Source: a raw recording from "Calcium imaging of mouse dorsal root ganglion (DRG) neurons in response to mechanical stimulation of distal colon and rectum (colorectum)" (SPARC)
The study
The authors record calcium signals in mouse dorsal root ganglia (DRG) still connected to the colorectum ex vivo, superfused with 32–34°C Krebs solution, while applying mechanical and chemical stimuli to the colorectum, to characterise its sensory neurons and locate them among spinal levels.

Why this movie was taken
It is one of many recordings in the collection, here the T12 ganglion of mouse 20201006 (saline group; sex and age not given). VGLUT2 sensory neurons express GCaMP6f (brighter when calcium rises); widefield. The file name indicates graded distension, steps from 15 to 60 mmHg; onset times are not recorded. "Lyr2" is unexplained, perhaps a focal layer. Only a small share of a ganglion's neurons serve the colon. Left: fluorescence as deposited, reduced in size. Right: same field, aligned, each spot's rise over baseline relative to its surroundings (black none, white 5%), lightly smoothed; it hides field-wide changes, and focus shifts, movement, debris or dust can light it up. One frame in 7 of 1225 was kept (175), so brief events may be missed. No time stamps or scale; complete recordings in this series last about 30 to 35 s.

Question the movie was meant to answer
Do any neurons in this ganglion change their calcium signal during colorectal distension, and if so which and when?

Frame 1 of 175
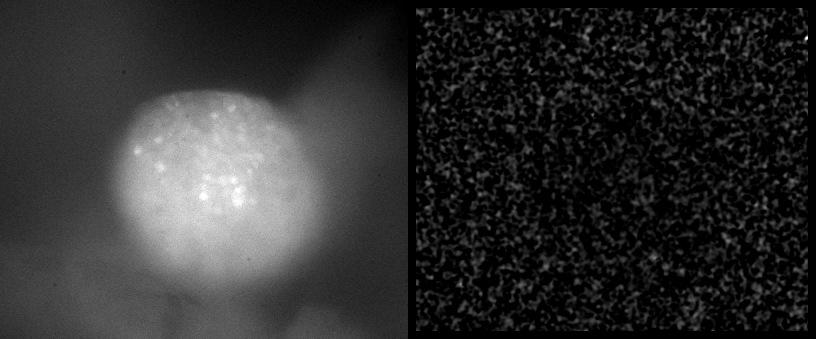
The T12 ganglion holds the cell bodies of sensory neurons whose axons split, one branch running to the periphery and the other to the spinal cord. Only a minority are likely to reach the colorectum, in mice mainly through the splanchnic pathway at this level. From other work, stretching the gut wall depolarises mechanosensitive endings. If spikes result, they travel along the axon and can invade the soma, where voltage-gated calcium channels open and the calcium entering makes GCaMP6f brighter. Soma fluorescence therefore reports firing that began far away in the gut, and the planned 15 to 60 mmHg steps could separate low-threshold afferents from those needing stronger, potentially noxious distension.

At this moment the ganglion looks quiet. A few dozen somata stand out, in a cluster near its centre and scattered toward one edge, above a diffuse glow that probably comes from labelled neurons out of focus. Their brightness alone does not mean they are firing: it could reflect more GCaMP6f, higher resting calcium, sharper focus or, in some, injury. The rise-over-baseline map shows only fine grain inside and outside the ganglion, with no soma-sized rise, so no neuron is detectably responding yet. Whether pressure has already been applied cannot be told.

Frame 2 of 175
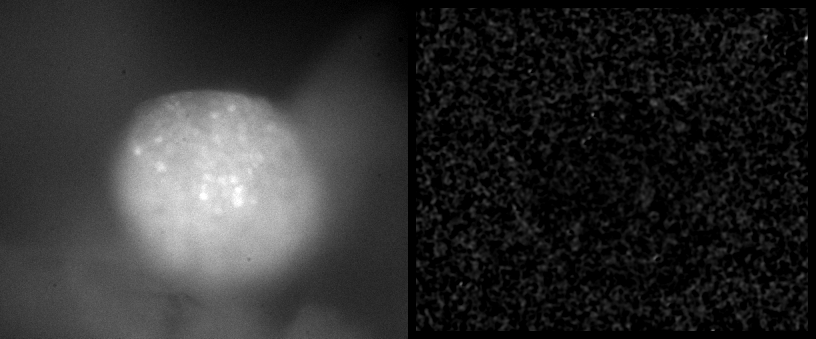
The ganglion's neurons still show no detectable calcium response. The same somata stand out in the central cluster and near the edge, with no clear change in brightness, and none produces a soma-sized rise in the map. The few new specks there are smaller than a cell body, and some have a dark notch beside them, as expected when a sharp edge or particle shifts slightly; calcium filling a soma should brighten the whole cell.

If this recording lasts about as long as others in the series, only about 0.2 s has passed. GCaMP6f can begin to brighten that quickly during a burst of spikes, but a few spikes, or calcium just starting to build up, could stay below the noise. The silence therefore fits colonic afferents at rest, or a pressure still below their threshold, but cannot tell these apart or rule out sparse firing.

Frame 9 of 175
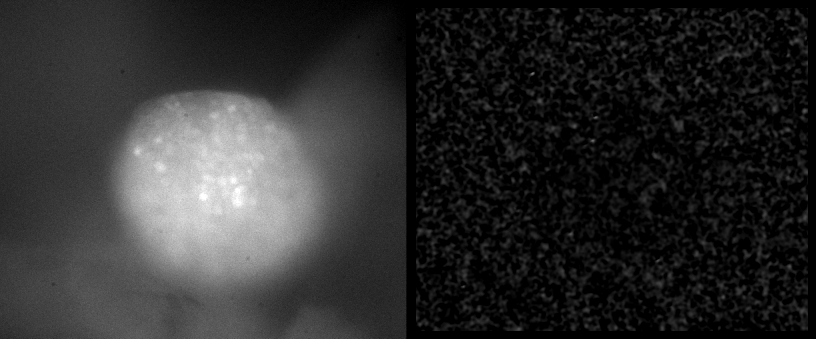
The neurons remain without a convincing calcium response, but the ganglion itself may now be feeling the gut move. In the last frame or two the whole tissue shifts slightly against fixed dust on the optics, by a small fraction of a soma's width. That could be the colorectum being distended and pulling on the attached nerve, though handling or perfusion could also do it.

The bright somata of the central cluster and near the edge hold their brightness. One faint patch near the ganglion's margin, about as large as a cell body, appears early and then keeps a nearly constant level of about 1%. Firing would make it rise and fall, so slight refocusing or slow drift is likelier.

This interval covers about 1.4 s. In lumbosacral ganglia recorded with the same indicator, one spike usually raised soma fluorescence by more than 3% and the signal returned to baseline within 1 to 2 s [PMC6513768]. A vigorous discharge in a well-focused neuron should therefore have left a trace even with most frames dropped. Single spikes in cells out of focus could still go unseen, so colonic afferents in this focal plane are probably not firing strongly yet.

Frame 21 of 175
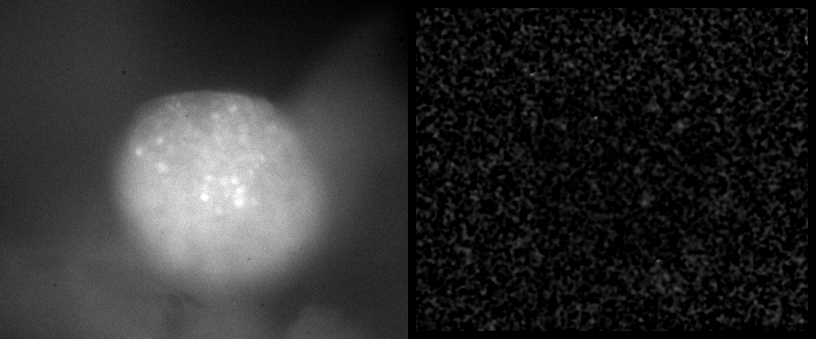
No neuron in the ganglion has yet produced a clear calcium response. The faint patch near the margin holds roughly the same low level, about 1%, through the interval with only small flicker. A neuron firing at a low rate should show separate rises and falls as each small calcium load is cleared, so this steady offset is more likely slow drift or refocusing of a soma against its baseline.

A second weak spot appears over the bright central cluster in the last few frames, when the tissue image also jumps slightly sideways. High-contrast somata there would turn even a tiny shift into an apparent rise, so I do not count it as activity.

Between the central cluster and the margin, one small soma flickers just above the grain for a second or two and then drops back. A spike or two could do this, but it is too faint to count.

The ganglion stays shifted from where it began. If gut distension is pulling it, over what is probably about 2 s no group of neurons has been recruited together.

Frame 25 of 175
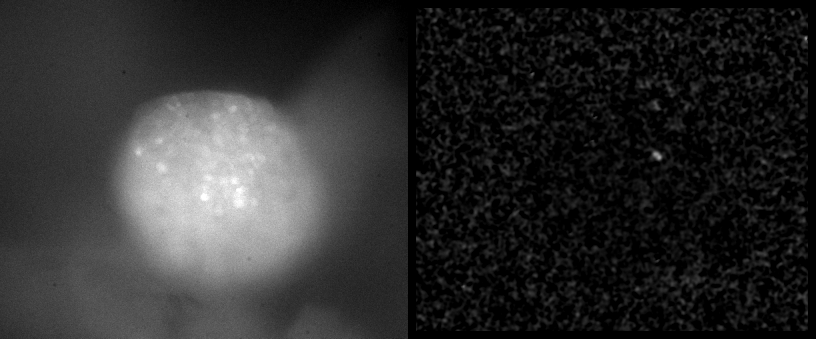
One neuron now gives the first convincing calcium response, between the central cluster and the margin, probably because several spikes have invaded its soma. A soma-sized rise is barely detectable at first, then becomes clear and strengthens over the last two frames, probably within about 0.4 s. That fits calcium entering through voltage-gated channels and GCaMP6f following it; the raw fluorescence of this soma rises by about 4% against its surroundings. The brighter central somata, which movement should light up most, stay quiet, so a local calcium rise is more likely than a shift.

A second, weaker spot grows nearer the ganglion's edge over the same frames. It could be another neuron sharing the input, but is too faint to count yet. The steady patch near the margin does not build, and the spot over the central cluster has faded, so both look less like activity.

The response starts probably 2.5 to 3 s after the ganglion first shifted, while it is still displaced. If that shift marks a distension step, this cell did not fire at its onset; a slowly recruited afferent or spontaneous firing are both possible.

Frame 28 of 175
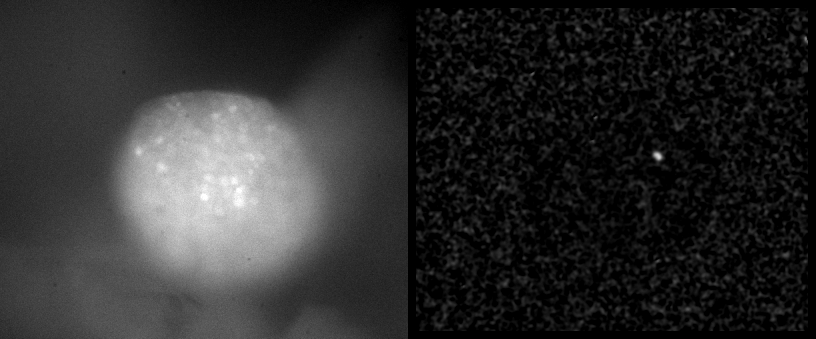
The responding neuron keeps its calcium raised and adds to it, so it has probably gone on firing past the first burst. Its soma-sized rise stays in place in every frame, fills out and ends somewhat stronger than at the start, though it gains more slowly than at onset. Over what is probably about 0.6 s, calcium entry has therefore kept up with or exceeded removal by pumps and mitochondria. A brief burst could also leave such a plateau, because somatic calcium and GCaMP6f decay slowly, so only a longer hold would argue for continued spiking.

The weaker spot near the ganglion's edge is gone by the next kept frame, so it was probably noise or slight movement, not a second neuron sharing the input. No other soma joins. A lone, sustained responder fits the sparse colonic supply of this ganglion and a slowly adapting stretch afferent, but an ongoing spontaneous discharge would look the same.

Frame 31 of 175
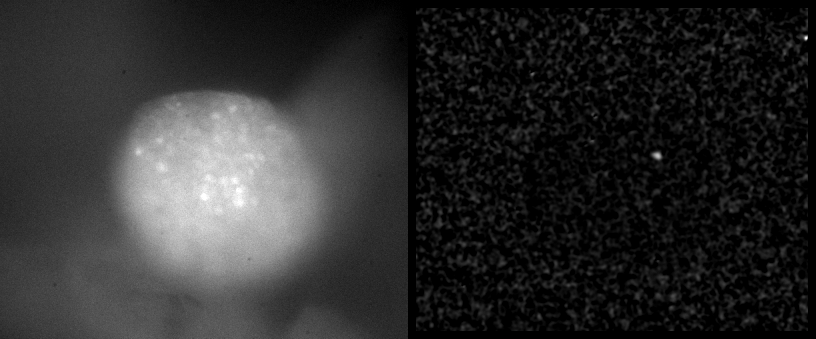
The responding neuron's calcium is now starting to fall, so its firing has probably slowed or stopped. Its soma-sized rise stays strong at first, then weakens over the last two kept frames, ending clearly dimmer but still well above the grain. Pumps and mitochondria would now be removing calcium faster than spikes admit it. The quick climb, short plateau and slower start to the decline are what a single burst would give, so my suggestion of a sustained, slowly adapting discharge loses ground. If the fall continues, a brief burst becomes the better reading, either as a rapidly adapting response to a pressure change or as spontaneous firing. A small focus shift could also dim one soma, and one or two frames of decline do not settle it.

No other soma joins. The tiny paired bright and dark specks are too small for cell bodies and suggest slight movement, and the new bright point at the field's edge lies outside the ganglion.

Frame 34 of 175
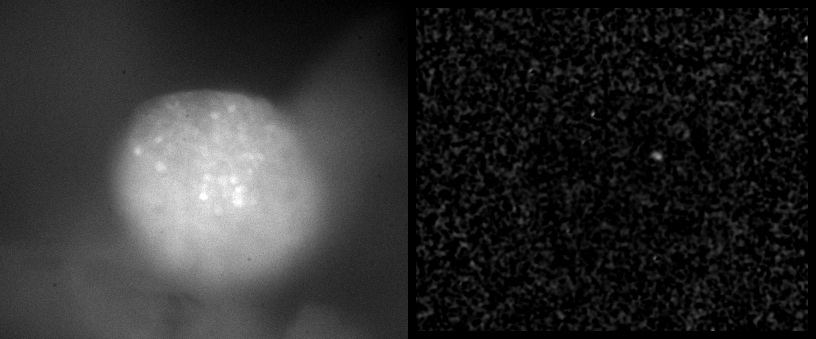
The responding neuron still holds raised calcium, but its recovery is uneven. Its soma-sized rise weakens over the first two kept frames, then edges up in the last, staying well above the grain throughout. The early fall fits pumps and mitochondria clearing calcium after firing. The late halt could mean a few further spikes topping it up, but one frame's difference is within what noise or slight refocusing could cause. Calcium has probably stayed up for nearly 2 s since onset, so slow clearance and weak continued firing both remain possible.

The ganglion springs back abruptly toward its starting position at the beginning of this interval, after probably 4 to 5 s displaced, about as long as a held distension step might last. If this is the gut being released, the neuron began to dim just before it and keeps part of its calcium after it, so its activity does not simply follow the stretch.

A faint rounded patch appears between this neuron and the ganglion's margin in the last two frames. It is ring-like with a dark flank, so the tissue shift is a likelier cause than calcium filling a second soma. No other neuron has convincingly joined.

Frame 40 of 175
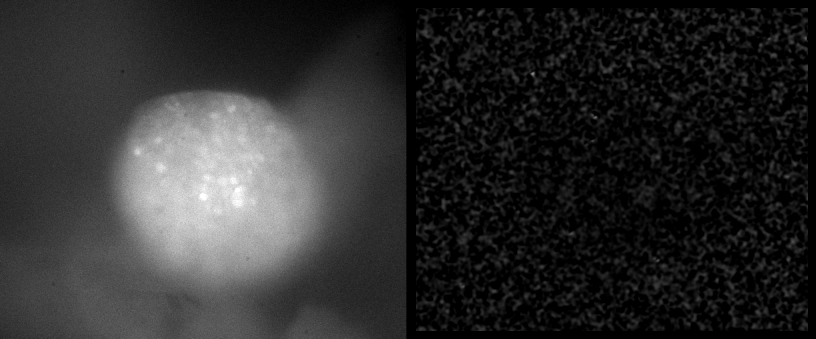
The responding neuron has recovered: its firing has probably stopped, and pumps and mitochondria have returned soma calcium close to rest. Its soma-sized rise is still strong one kept frame on, then shrinks in each frame until it is lost in the grain, so the halt noted last time was brief. The final fall probably took about 1 s, ending a response of roughly 3 s.

That quick clearance makes me revise the single-burst reading I favoured earlier: if this cell can clear its calcium in about 1 s, repeated spikes probably held it up for the preceding 2 s. In other DRG work, though, mitochondria releasing stored calcium can also prolong a plateau after a large load.

No other neuron convincingly joins. The ring-like patch fades, supporting shift or defocus, and a weak spot nearer the margin appears only briefly. One short discharge fits either an afferent adapting to distension or spontaneous firing; a repeat at a later pressure step would favour distension.

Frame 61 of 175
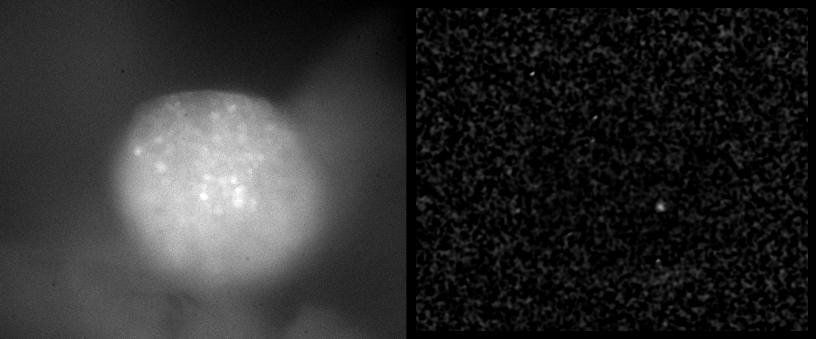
A different neuron, beside the central cluster, now shows what is probably the start of a calcium event, after about 4 s in which the ganglion stayed quiet. The rise-over-baseline map holds only its grain until the last two frames, then a compact, roughly soma-sized rise stands out at the cluster's edge. Its quick appearance fits spikes invading a soma and opening its calcium channels. It lies several soma widths from the earlier responder, so this is a second cell.

I would hold this as provisional. Only the last frames show it, and the raw fluorescence there has risen only about 2%; yet the brighter neighbours, which a focus shift should also affect, stay dark.

The ganglion has again been shifted sideways, abruptly and slightly farther than before, since the start of this interval. If that is a second, stronger distension step, the first responder stays silent through it, which argues against stretch as its simple drive, and the new cell begins only probably 3 to 4 s into it. A high-threshold or slowly recruited afferent could do this, as could spontaneous firing.

The broad faint patch that comes and goes near the ganglion's margin is larger than a soma and suggests movement or defocus.

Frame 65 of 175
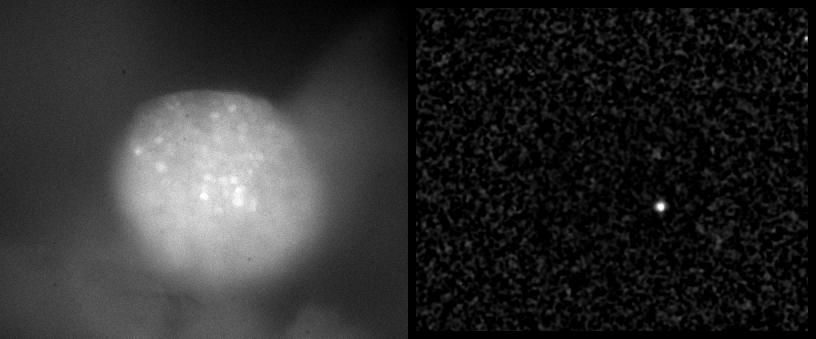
The neuron beside the central cluster is now in a clear calcium response, so I upgrade what I called provisional: it has probably kept firing, with calcium entering its soma faster than pumps and mitochondria remove it. Its rise strengthens and rounds out to fill a compact soma-sized spot over what is probably 0.7 to 0.8 s, fastest at first. The map reaches its 5% ceiling there, but raw fluorescence against the surroundings also slows its climb, at about 6 to 7%, so the approach to a plateau is partly real. The brighter neighbouring somata stay dark, so refocusing is unlikely to explain it.

This steady build suggests a train of spikes rather than one or two. In the last frame a faint patch appears at the place of the first responder, which may be starting to fire again.

That same frame is when the ganglion springs back from its second displacement. If this is release of the gut wall, the strong neuron does not lose calcium with it, and the first responder would be starting at the release rather than during the stretch.

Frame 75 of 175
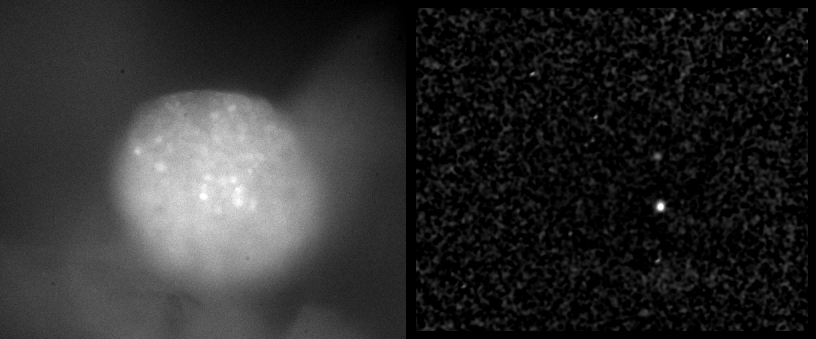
The neuron beside the central cluster keeps its calcium high, and the first responder has fired again more weakly. The strong rise holds near 7 to 8% for what is probably nearly 2 s, so spikes are likely still admitting calcium about as fast as it is cleared. Slow release from mitochondria could also hold it up.

The weaker rise lies on the same soma that responded first. It builds over roughly 1.4 s to a compact, soma-sized spot, a little smaller than its first event, then starts to fade. Its return at the same place with the same outline makes a real calcium event far likelier than refocusing, and suggests a cell that fires in bouts.

The ganglion rests near its starting position for most of this interval and is pulled aside a third time near the end. Both cells are therefore active while the gut is probably relaxed, and the first responder fades as the new displacement begins. That does not look like drive by stretch. Independent spontaneous firing, contractions of the gut wall, or cross-excitation between somata, described in other DRG work, could produce it.

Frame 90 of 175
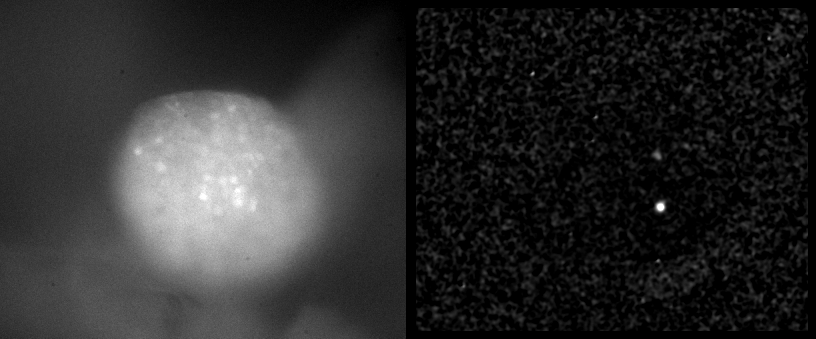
The neuron beside the central cluster has probably kept firing and even increased its load: its raw fluorescence climbs further, from about 7% to a maximum near 9.5% late in the interval, a gain the map's 5% ceiling hides. Its calcium has now been up for probably 5 to 6 s. GCaMP6f in DRG somata usually returns to baseline within 1 to 2 s [PMC6513768], so one burst would have faded; continued spiking is the better reading, although mitochondrial release could contribute.

The first responder's second bout declines gradually, reaching the grain after probably 1 to 1.5 s. It stays there for less than 1 s, then rises again at the same place over the last few frames, starting a third bout. A gradual fall and a fresh build are what clearance followed by new spikes would give, so flickering focus is unlikely.

The ganglion stays displaced for the third time throughout. The long responder's further climb would fit a slowly adapting afferent under stronger stretch, but it was already near plateau before this displacement, so a tonic spontaneous discharge fits too. No other soma convincingly joins; recruitment remains sparse.

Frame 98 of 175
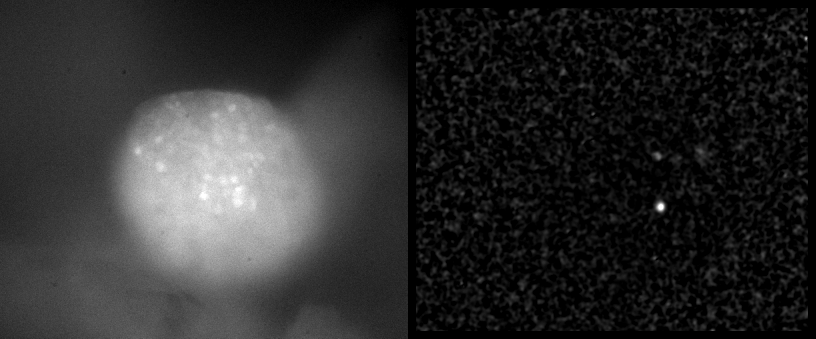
The neuron beside the central cluster is passing its peak: its calcium has been up for probably 7 to 8 s, but raw fluorescence eases from about 9% to a little over 7% while the map, at its ceiling, still looks strong. Its spikes have therefore probably begun to thin out. The easing starts while the ganglion is still displaced, so if the gut is being held stretched this is adaptation, not release.

The first responder's third bout persists for probably 1.5 s, dipping once and partly returning. Each rise sits on the same soma with nearly the same outline, so this is a real, modest calcium load, probably from sparse firing.

A fainter, more diffuse patch emerges farther toward the ganglion's side margin and flickers. It could be a deeper neuron blurred by tissue, but a broad patch at the opposite, lower margin fades over the same interval, so a small tilt or focus change is at least as likely. I do not count it as a third responder yet.

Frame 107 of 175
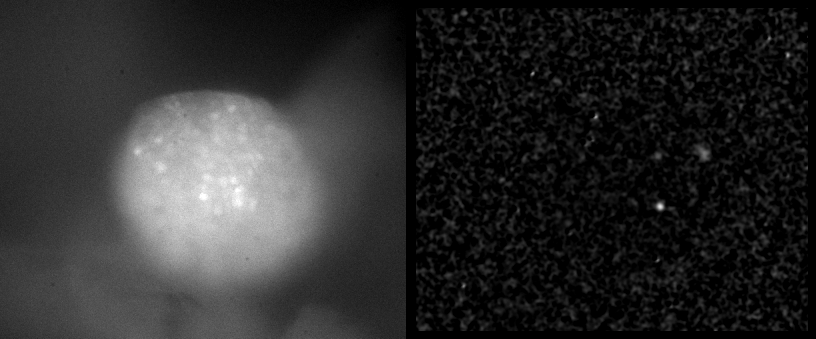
The neuron beside the central cluster is recovering, so its firing has probably slowed further. After probably 8 to 9 s of raised calcium its raw fluorescence falls from about 6.5% to 4.5% over about 1.8 s, now visible as a shrinking, dimmer spot. The first responder's first event was lost within about 1 s, so this slower decline suggests spikes thinning out rather than stopping, although a larger load, buffered by mitochondria, could also clear slowly.

The first responder's third bout peaks early, at about 4%, then falls to about half, as a small calcium load would.

The diffuse patch toward the side margin dips, then returns and strengthens, so I dismissed it too readily. It could be a deeper neuron blurred by overlying tissue, starting as the others decline. Its outline is broad and shifts, which keeps it a candidate.

The ganglion has sprung back to rest for about 1.4 s and is pulled aside a fourth time, farther than before, near the end. If this is the strongest distension step, it begins while both established responders are losing calcium, and neither brightens at its onset.

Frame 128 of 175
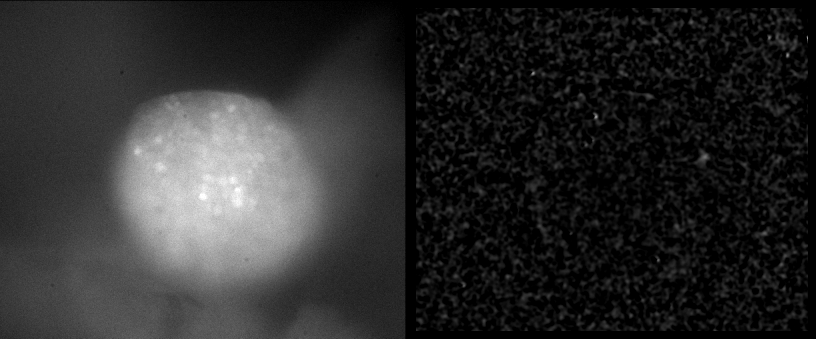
The neuron beside the central cluster has now recovered, so its long discharge has probably ended, with pumps and mitochondria returning soma calcium close to rest. Its rise dims steadily, is about a quarter of its peak near the middle of the interval and is then lost in the grain, ending a response of probably 11 to 13 s. The whole decline took probably 6 to 7 s, much longer than GCaMP6f itself needs to recover in DRG somata, 1 to 2 s [PMC6513768], so spikes probably thinned out gradually before stopping.

The ganglion remains in its fourth and largest displacement throughout. If that is the highest pressure, this neuron fell silent under it. Strong adaptation could explain that, but a spontaneous bout finishing is at least as likely.

The first responder's third bout ends, and a smaller, brief fourth one follows at the same soma before that too is gone.

The diffuse patch toward the side margin persists after the strong responder fades, weakening only late. Lasting probably 4 s here, it is likelier to be a deeper, blurred neuron, but its changing outline keeps slight movement possible.

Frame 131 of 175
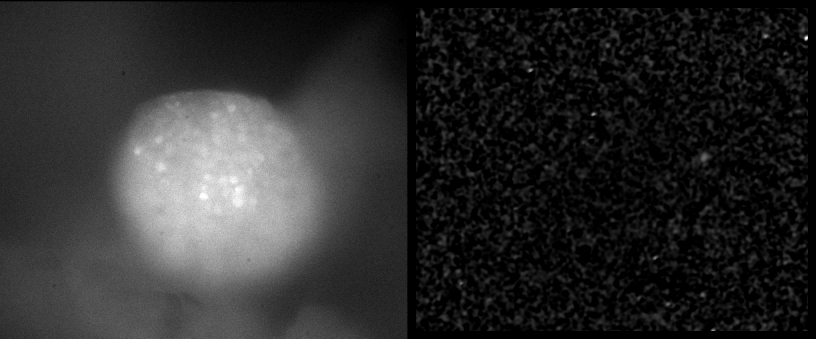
The candidate neuron toward the ganglion's side margin still has raised calcium, and it now looks more like a real responder than it did. Within this interval the ganglion springs back from its largest displacement, the biggest movement so far, and fixed dust specks light up because of it. Yet the rise at the margin stays in place on the tissue in all the kept frames, probably about 0.6 s, and draws in from an irregular, tailed patch to a compact, roughly soma-sized spot. Movement alone explains that poorly. A low rate of firing could hold calcium at this level, as could a slowly clearing load, in a soma blurred by lying deep or near the ganglion's curved edge; slow refocusing is still possible.

The neuron beside the central cluster and the first responder stay in the grain, with no sign of renewed firing at what is probably the release of the gut wall. If this third cell is firing, it is doing so independently of them, through different stretch sensitivity or spontaneously.

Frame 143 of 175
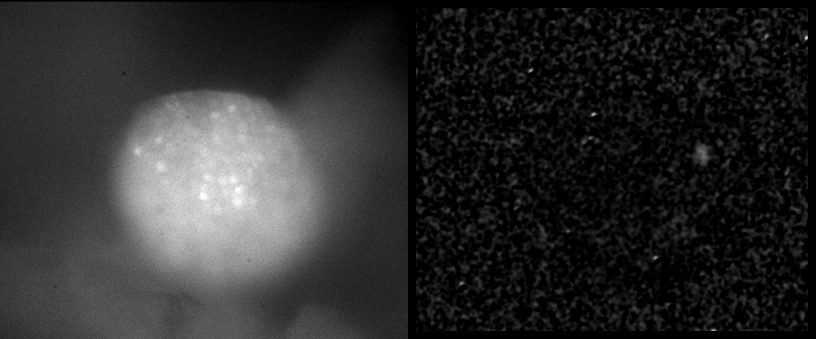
The neuron toward the ganglion's side margin is adding calcium, so it has probably kept firing, perhaps faster than before. Over probably 2.3 s its rise first softens, then strengthens unevenly to about 3% and fills out to a spot somewhat larger than the other responders' somata, as a cell blurred by depth would. It stays well below the map's ceiling, so its levelling is not clipping: calcium entry and removal may be nearing balance. One burst followed by clearance would have faded, whereas a slow climb suits repeated spikes outpacing pumps and mitochondria. I now count it as a probable third responder; slow focus drift remains possible, because the soma is not distinct in the raw image.

The neuron beside the central cluster is not wholly quiet. A small rise of about 2% returns at exactly its position early in the interval and is cleared in probably about 1 s, as a spike or two would leave. The first responder stays silent.

The ganglion is back at rest, so if its shifts mark distension, both cells are active after release. That favours spontaneous firing or a delayed after-discharge.

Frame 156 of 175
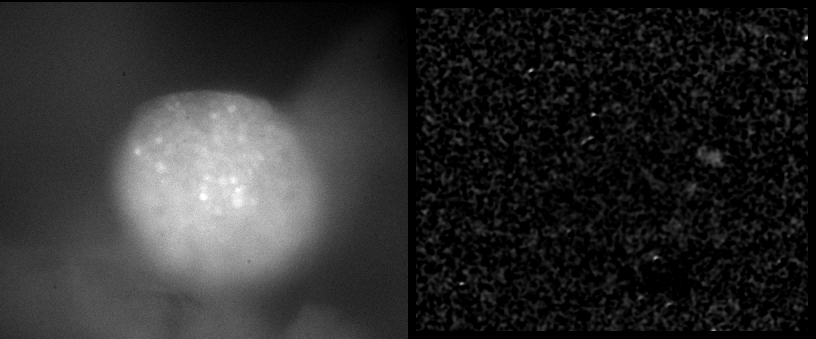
The third responder, toward the ganglion's side margin, passes its peak, and a neighbour touching it may be starting to fire. Its rise is strongest near the middle of the interval, at about 4%, then dims over the last second or so, as pumps would produce if spikes thinned out. Meanwhile the signal extends toward the margin, and by the end its weight lies there, in a broader, weaker patch wider than one soma. Calcium cannot carry a cell body sideways, and the new part is centred nearly two soma widths away, so an adjacent neuron loading as the first clears is plausible; a slow drift of the tissue over the same frames keeps shifting or refocusing possible.

A faint spot nearer the centre persists through the last three samples, but stays close to the grain. A dark area also deepens near the lower margin, where no response was seen, which fits a slight tilt or focus drift. I therefore keep the third cell as probable and the neighbour as a candidate only. The two earlier responders stay quiet.

